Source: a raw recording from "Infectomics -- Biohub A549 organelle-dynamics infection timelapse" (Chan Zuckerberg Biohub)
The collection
Live A549 human lung adenocarcinoma cells carrying fluorescent reporters were filmed in 3D on Mantis, a combined label-free and light-sheet microscope, to record organelle dynamics. With this marker there are 81 fields each of uninfected control (well B2), dengue virus at MOI 5 (B3) and Zika virus at MOI 5 (B4).
This movie: one dengue field from well B3, not chosen for what it shows, so it may be uneventful. Left: fluorescence, green = CAAX-mScarlet (plasma membrane), magenta = H2B-IFP (nucleus). Right: label-free phase of the same field, one plane. 11 frames, 120 min apart, from 5 to 25 h after infection (taking the archive's 'hours post perturbation' as the first frame); 0.260 µm per pixel. Virus was added before filming starts. No channel reports which cells are infected. The fluorescence is a projection that may not span the cells' full depth, shown with gamma 0.7 and fixed contrast; the brightest parts can saturate. Bleaching, drift and focus are uncorrected. Fields of one well can overlap, so they are not independent replicates.
Question the movie can be used to ask: do the shape, membrane, nuclei, number or behaviour of cells in a dengue-exposed well change between 5 and 25 h, and does any change differ from uninfected or Zika wells?

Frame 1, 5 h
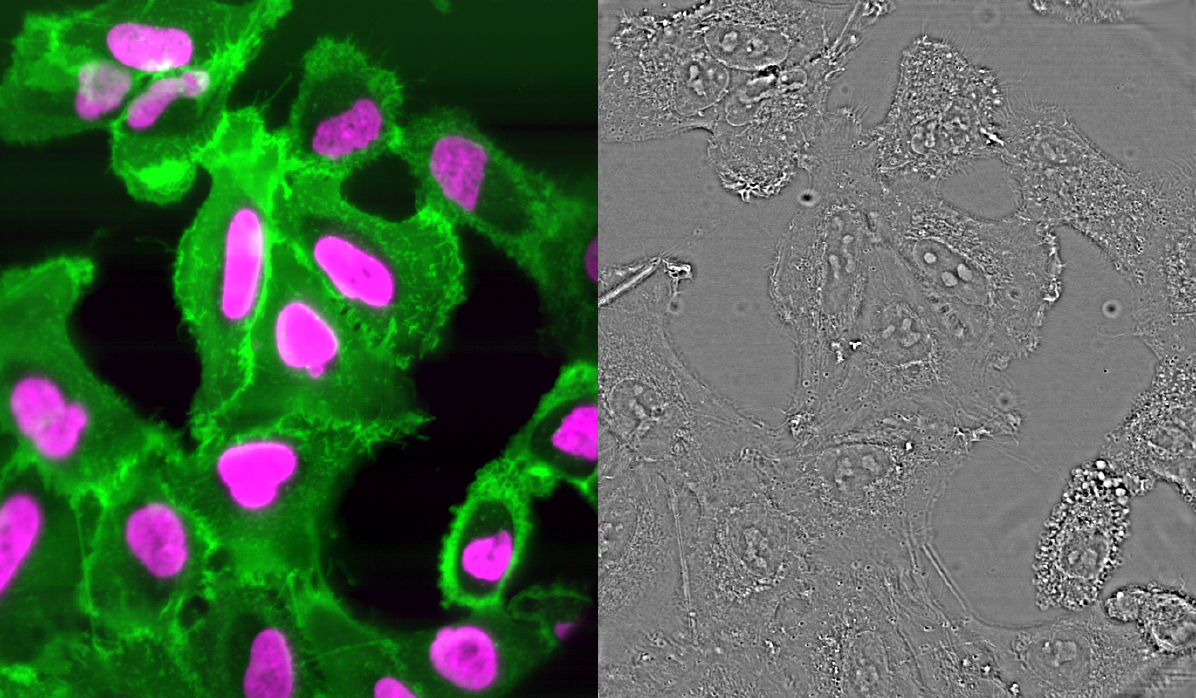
These A549 cells are a lung carcinoma line that grows as a loose, motile epithelial sheet, and they are meeting dengue virus. CAAX-mScarlet is lipid-anchored to the inner face of the plasma membrane, so it reports edges, folds and protrusions, while H2B-IFP sits in nucleosomes and reports chromatin shape, division and death. From other work, dengue enters by endocytosis, releases its RNA from acidified endosomes, and translates and replicates on remodelled ER membranes. At 5 h most infected cells would probably be in early translation and replication, before much new virus is released. The movie can test whether shape, adhesion, division or survival changes later, though not which cells are infected.

At this point the cells look largely healthy and in interphase. Most are flat and well spread, with smooth-edged nuclei and distinct nucleoli in phase, and membrane-rich microvilli or filopodia decorate their surfaces and borders. The sheet is incomplete, leaving open substrate into which cells can migrate. One central nucleus carries a small bleb and others are lobed, irregularities common in this aneuploid cancer line. A narrow cell at the right is compact and studded with refractile beads. CAAX outlines many of them as small rings along its rim, so they are mainly surface blebs or folds, the spare membrane of a poorly spread cell, rather than cytoplasmic vesicles. With no earlier frame, none of this can be assigned to dengue.

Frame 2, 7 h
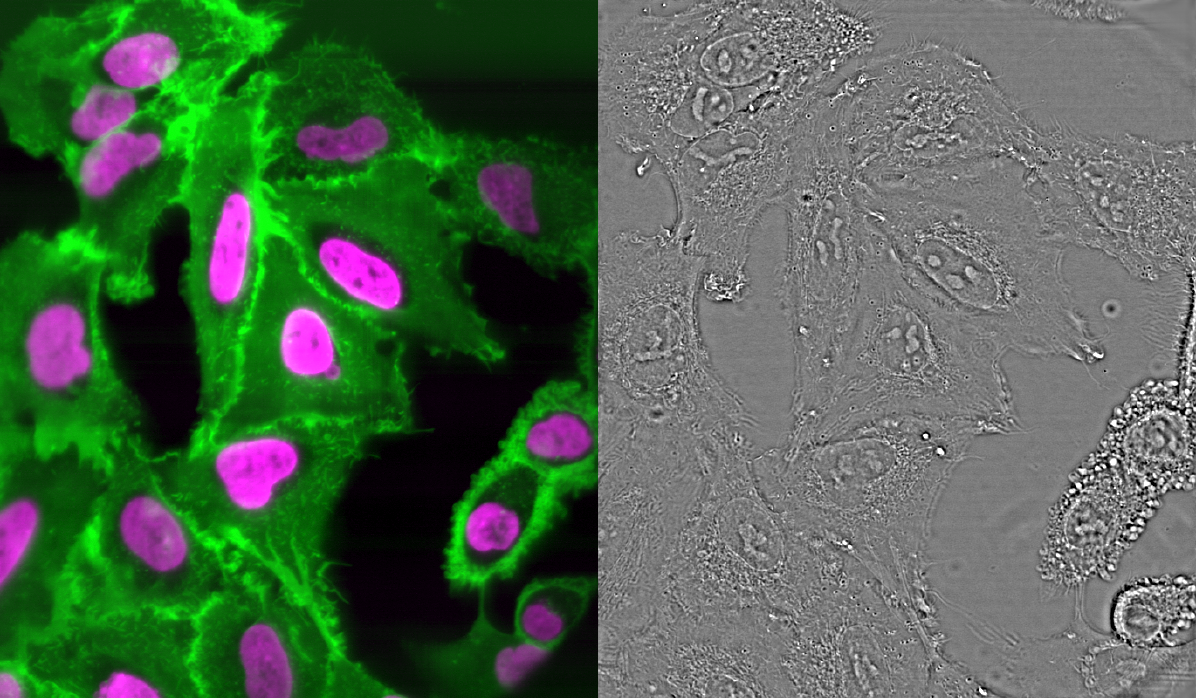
The sheet is behaving as motile epithelium, with cells crawling into open substrate. One upper-left cell, recognisable by its lobed nucleus, has advanced into the gap behind a membrane-rich, ruffled front. Its left neighbour has also extended, narrowing the bare space. Actin-driven protrusion and new adhesion probably power this. Near the top, a compact, granular cell has flattened and its nucleus has lengthened, but the projected nuclear area hardly changed (about 205 to 212 µm²). Its H2B-IFP dimmed along with other, unflattened nuclei, so bleaching or imaging depth explains that better than thinner-spread chromatin.

At the right, the bleb-studded cell has pulled off the flat cell below, leaving a single membrane tether. The neighbour now beside it looks thicker and carries similar beads along its edge. Both nuclei remain intact without condensed chromosomes or fragments, so this is neither clear mitosis nor apoptosis. Contraction with poor adhesion would explain it; dengue is only one possible cause. The small bleb on the central nucleus persists, suggesting a stable irregularity. No division or death is evident.

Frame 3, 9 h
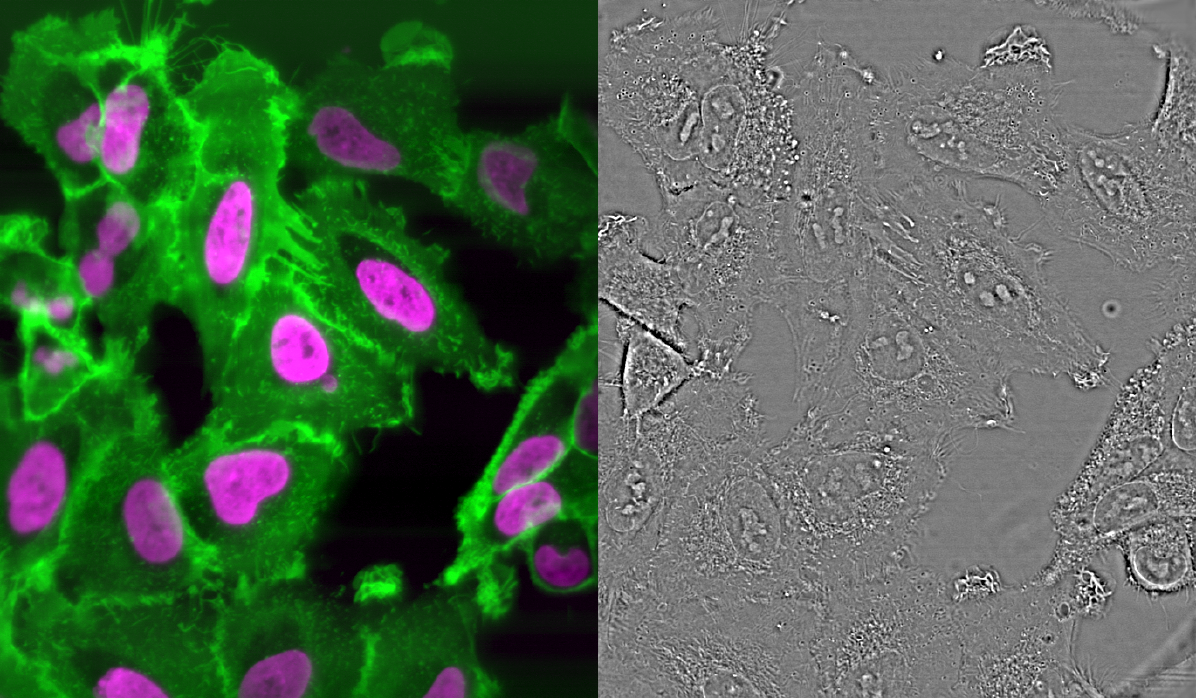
One cell on the left has probably divided. Its single large nucleus is gone, replaced by two small, thick cells with bright CAAX borders meeting at a shared interface, each holding several small H2B bodies. Two hours is long enough for rounding, segregation and the start of re-spreading, so these are probably early-G1 daughters. The split chromatin suggests lobed nuclei, or micronuclei from missegregation, which is common in aneuploid lines. Apoptotic fragmentation is less likely given two intact, membrane-bound cells, but whether they flatten will decide it.

Just above, an already lobed nucleus is now pinched into a dumbbell as its cell shifts, probably by mechanical squeezing. Motility continues: the central gap narrows, and a top cell has sent a ruffled protrusion into open substrate while its nucleus becomes smoother.

The granular pair on the right is flatter, less refractile and has intact nuclei, which weakens the idea of progressive damage there. Nothing here points specifically to dengue.

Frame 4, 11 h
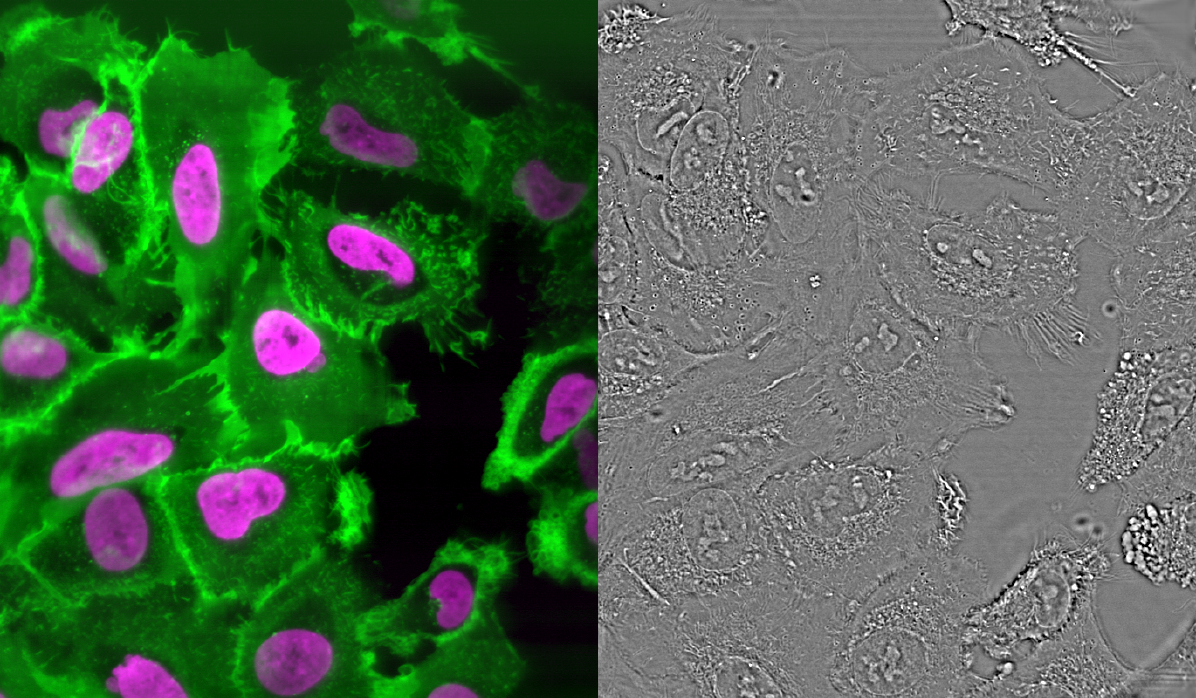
The suspected division is now better supported: the two small, thick cells on the left are gone, and two flat cells with continuous, interphase-like nuclei occupy about the same place. They are probably the re-spread daughters, so the split H2B at 9 h was more likely lobed early-G1 nuclei than apoptotic fragments. The dumbbell nucleus just above has relaxed into a smooth, elongated shape, which fits reversible squeezing.

Motility dominates elsewhere. The small central gap has closed as a cell from the left extends across it, bearing membrane spikes at its contact with the neighbour. The upper-central cell has pulled in its long tip, leaving fine retraction fibres on the substrate, and its surface is richer in membrane folds, perhaps storing the membrane freed by contraction. Its nucleus has become indented.

On the right, the bleb-studded pair has separated or shifted, and a thick cell body sits at the edge, its margin crowded with CAAX-lined blebs and loops. A compact cell nearby has probably crawled into the gap and flattened. No chromatin fragmentation is visible, and none of this is specific to dengue.

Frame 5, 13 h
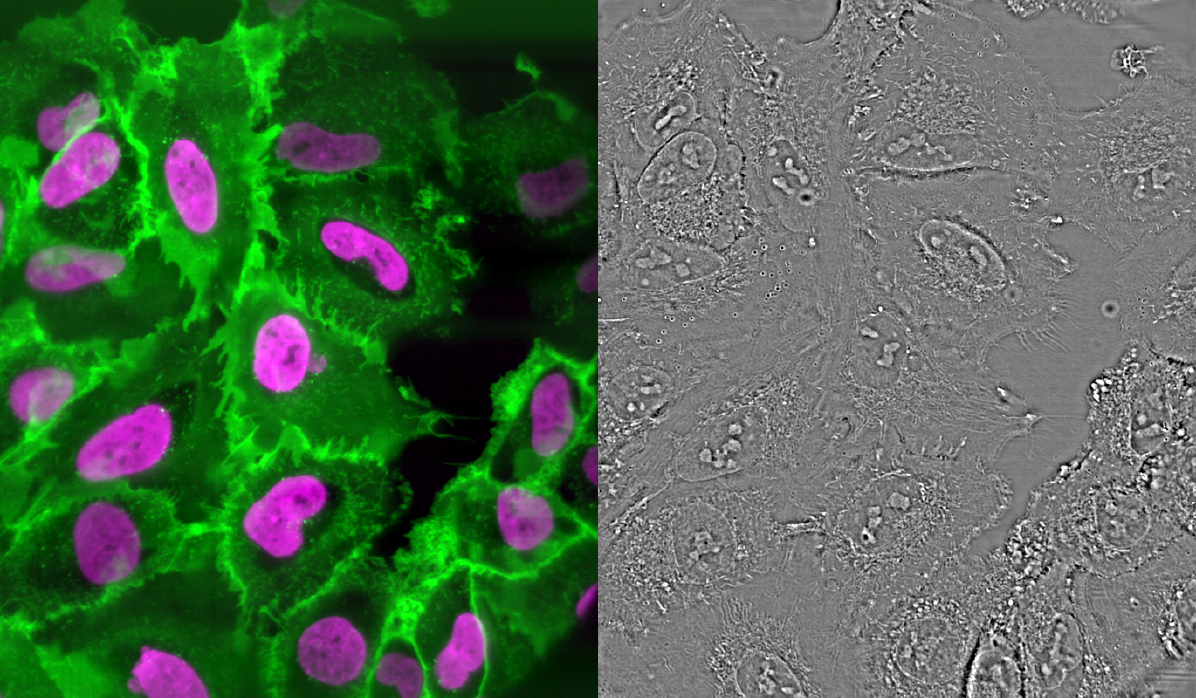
The thick, bleb-studded cells on the right are now spreading and closing the remaining gap from that side. Their membrane-rich, densely folded front has advanced towards the central cells, and behind it sharp CAAX-lined borders join them into a continuous group. The thick, bleb-covered body seen at 11 h has probably flattened, because a cell with an intact nucleus now occupies that area, which argues against it having been dying. Refractile beads still crowd the advancing edge within the CAAX-rich zone, so they are probably surface folds and blebs being drawn out as the cells spread; infection cannot be inferred.

The central cell sends thin membrane threads across the gap, either filopodia or retraction fibres, and its nuclear bleb persists. Its lower neighbour has replaced an isolated ruffled patch with a flat margin, while its nucleus has become more kidney-shaped. CAAX-positive dots at the notch probably mark endosomes or Golgi.

At the top, the tail-bearing cell has moved away, apparently leaving a membrane fragment behind. No mitosis or apoptosis is clear; the paired small cells at the bottom could simply be migrants.

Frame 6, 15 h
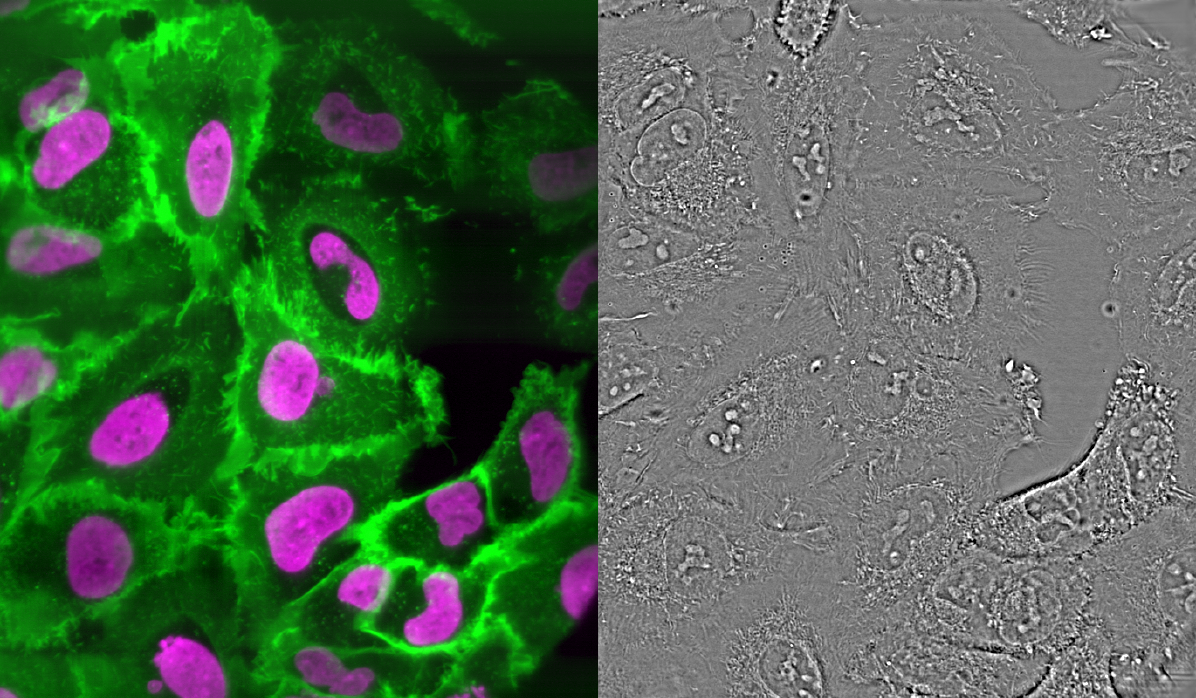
The right-hand group has switched from broad ruffling to a more tensed, collective shape. The dense membrane folds along its front have gone, and one cell now presents a smooth, concave, CAAX-rich edge with a strong phase outline. A contractile actomyosin arc between adhesions would explain this, though actin is unlabelled. That cell's nucleus has moved toward the central cells and become clover-shaped, probably through crowding or cytoskeletal pulling. Its upper neighbour has elongated and kept a ruffled tip, so protrusion there is now local rather than spread along the whole front.

Opposite, the central cell has replaced its fine threads with a thick ruffled margin, favouring active protrusion over simple retraction. Its nuclear bleb persists. Above it, the indented nucleus is now a narrow-waisted dumbbell curved around a granular, CAAX-spotted organelle cluster, probably Golgi and endosomes near the centrosome, which could itself press the notch. The kidney-shaped nucleus below has smoothed, so deformation is not progressing uniformly. At the bottom edge another nucleus carries several small H2B-positive buds.

The small cells at the bottom have probably migrated up into the group. No clear division or death appears, and nothing singles out dengue.

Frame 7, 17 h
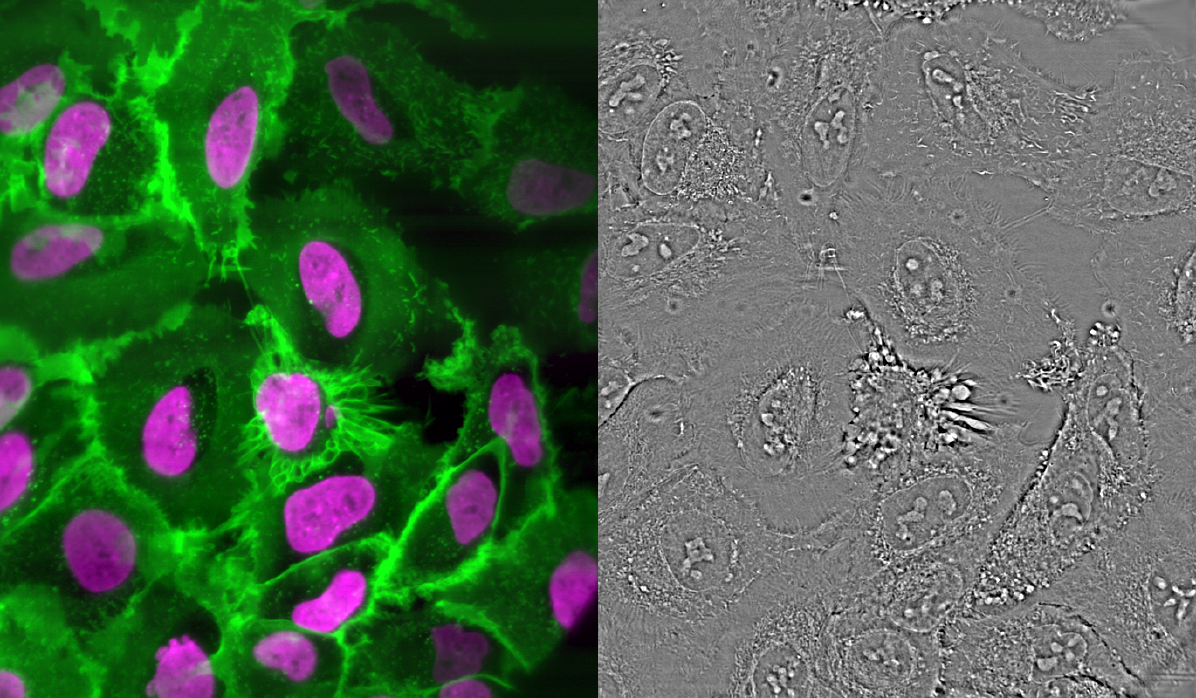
The central cell with the long-standing nuclear bleb has abruptly lost its spread shape. Its sheet-like body has drawn in around the nucleus, leaving CAAX-rich fibres radiating toward the old margin, and its edge is crowded with membrane-outlined loops and refractile swellings in phase. Strong actomyosin contraction with partial loss of adhesion would explain this: retraction fibres stay anchored while surplus membrane folds or blebs outward. H2B still fills one rounded, mottled nucleus, with the former bleb now a small body visibly apart from it, so neither condensed mitotic chromosomes nor apoptotic fragments are evident. Early mitotic rounding, early death or a reversible contraction all remain possible; dengue-induced damage is one candidate cause, but this is a single cell.

Its neighbours remain flat, and the cells above and to the right have narrowed the gap with ruffled margins, cutting its bare area by roughly 40% to about 750 µm² without closing it. The dumbbell and clover-shaped nuclei have both become smoother, supporting reversible mechanical deformation rather than progressive nuclear breakdown.

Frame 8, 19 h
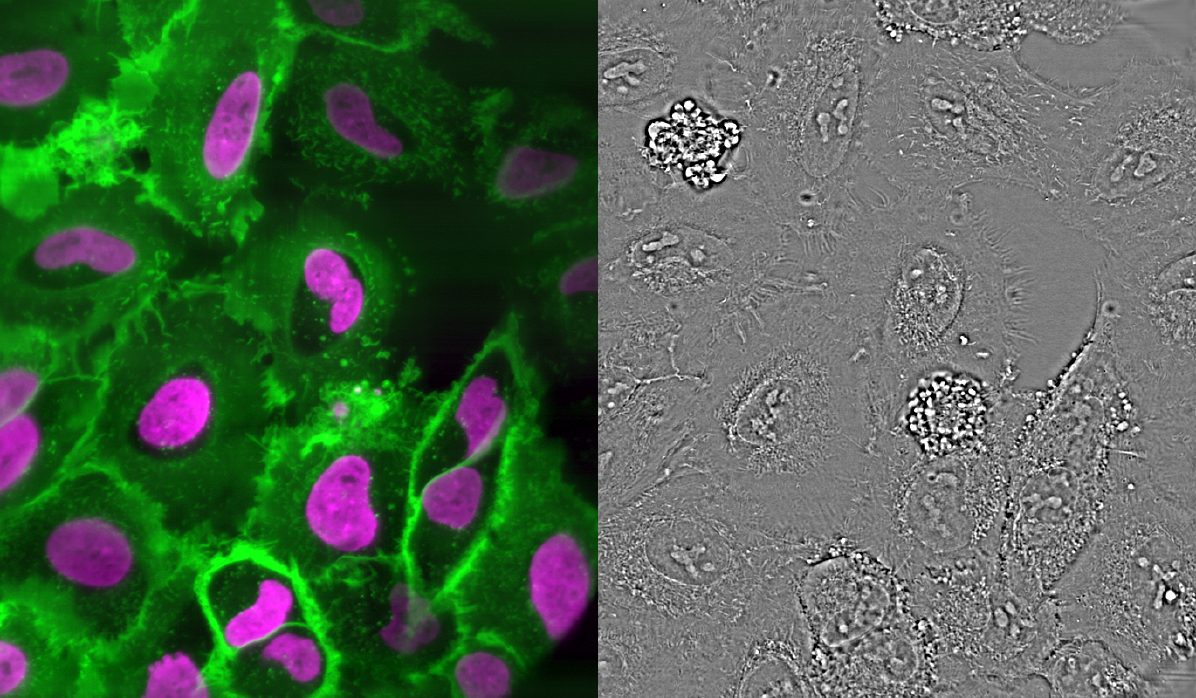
Two cells have probably died by apoptosis. The contracted central cell has collapsed into a tight cluster of refractile blebs, and its large nucleus is replaced by a few small H2B bodies among CAAX-rich fragments. This resolves the 17 h ambiguity: contraction was an early step in death, not mitosis or a reversible retraction. Caspase-driven actomyosin contraction and chromatin breakdown would explain this sequence.

In the upper left, a cell that was flat with an intact nucleus has become a similar bleb cluster, so its collapse took under two hours. Only a faint H2B trace remains there, through chromatin breakdown or because the rounded body lies above the projected depth.

Surrounding cells stay attached with intact nuclei, and the upper neighbour's nucleus has folded again. The right-hand gap has widened, bordered by retraction fibres, while the paired cells beside it have narrowed within thick CAAX borders. At the bottom another pair has drawn up into a thick, bead-rimmed dome with intact nuclei.

No such bleb cluster appeared in three uninfected fields at this time, so the two deaths fit dengue cytotoxicity. Few fields and unmarked infection still leave background death or imaging stress possible.

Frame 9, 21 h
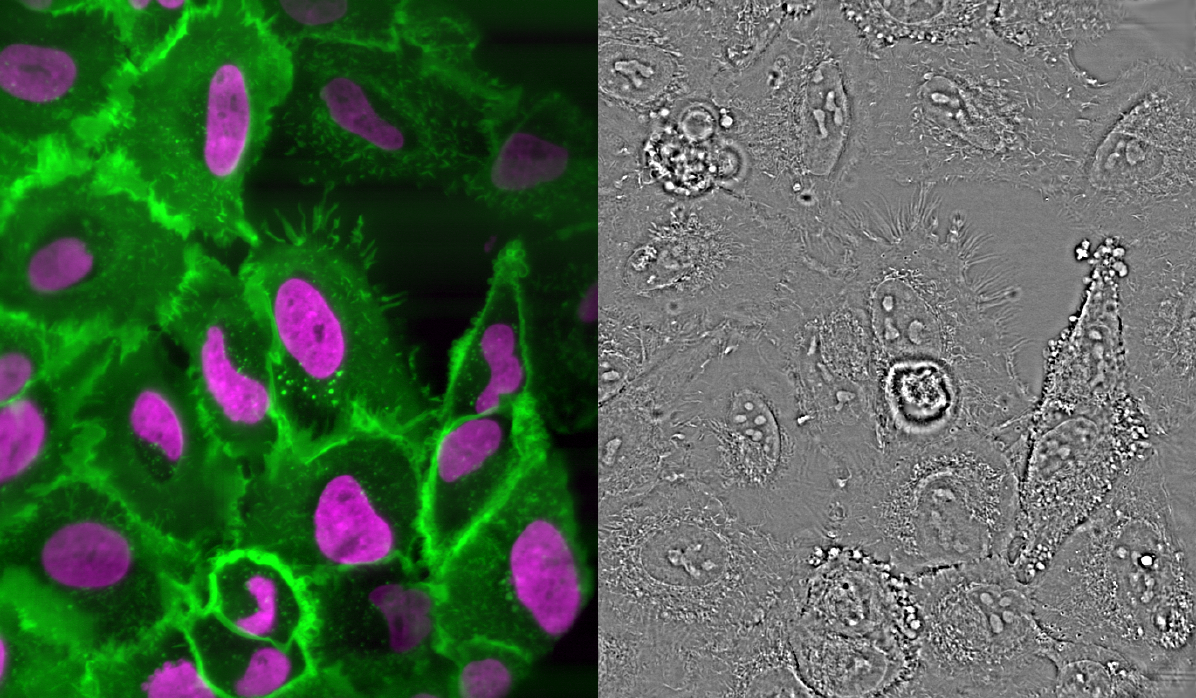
The sheet is clearing its dead cells and closing the space they left. The central corpse has become a compact, refractile sphere, defocused in phase and without detectable H2B or CAAX in the projection, so it has probably lifted off its neighbours. Living cells now meet along a CAAX border there. The cell above appears to have moved in, leaving a fan of membrane fibres at its open margin. CAAX dots near its nucleus are probably endosomes; engulfed debris is possible. The upper-left corpse now has large rounded swellings, suggesting late membrane failure.

Left of this cell, one large nucleus seems to have become two smaller ones, one curved and one with several round nucleoli. Division with fast re-spreading is likely, but migration could explain it since mitosis fell between frames.

The right-hand pair has drawn into a narrow wedge with refractile blebs at its tip, and its upper nucleus is more lobed. Both nuclei remain intact, so contraction or early distress fits, not established death. No new death is evident.

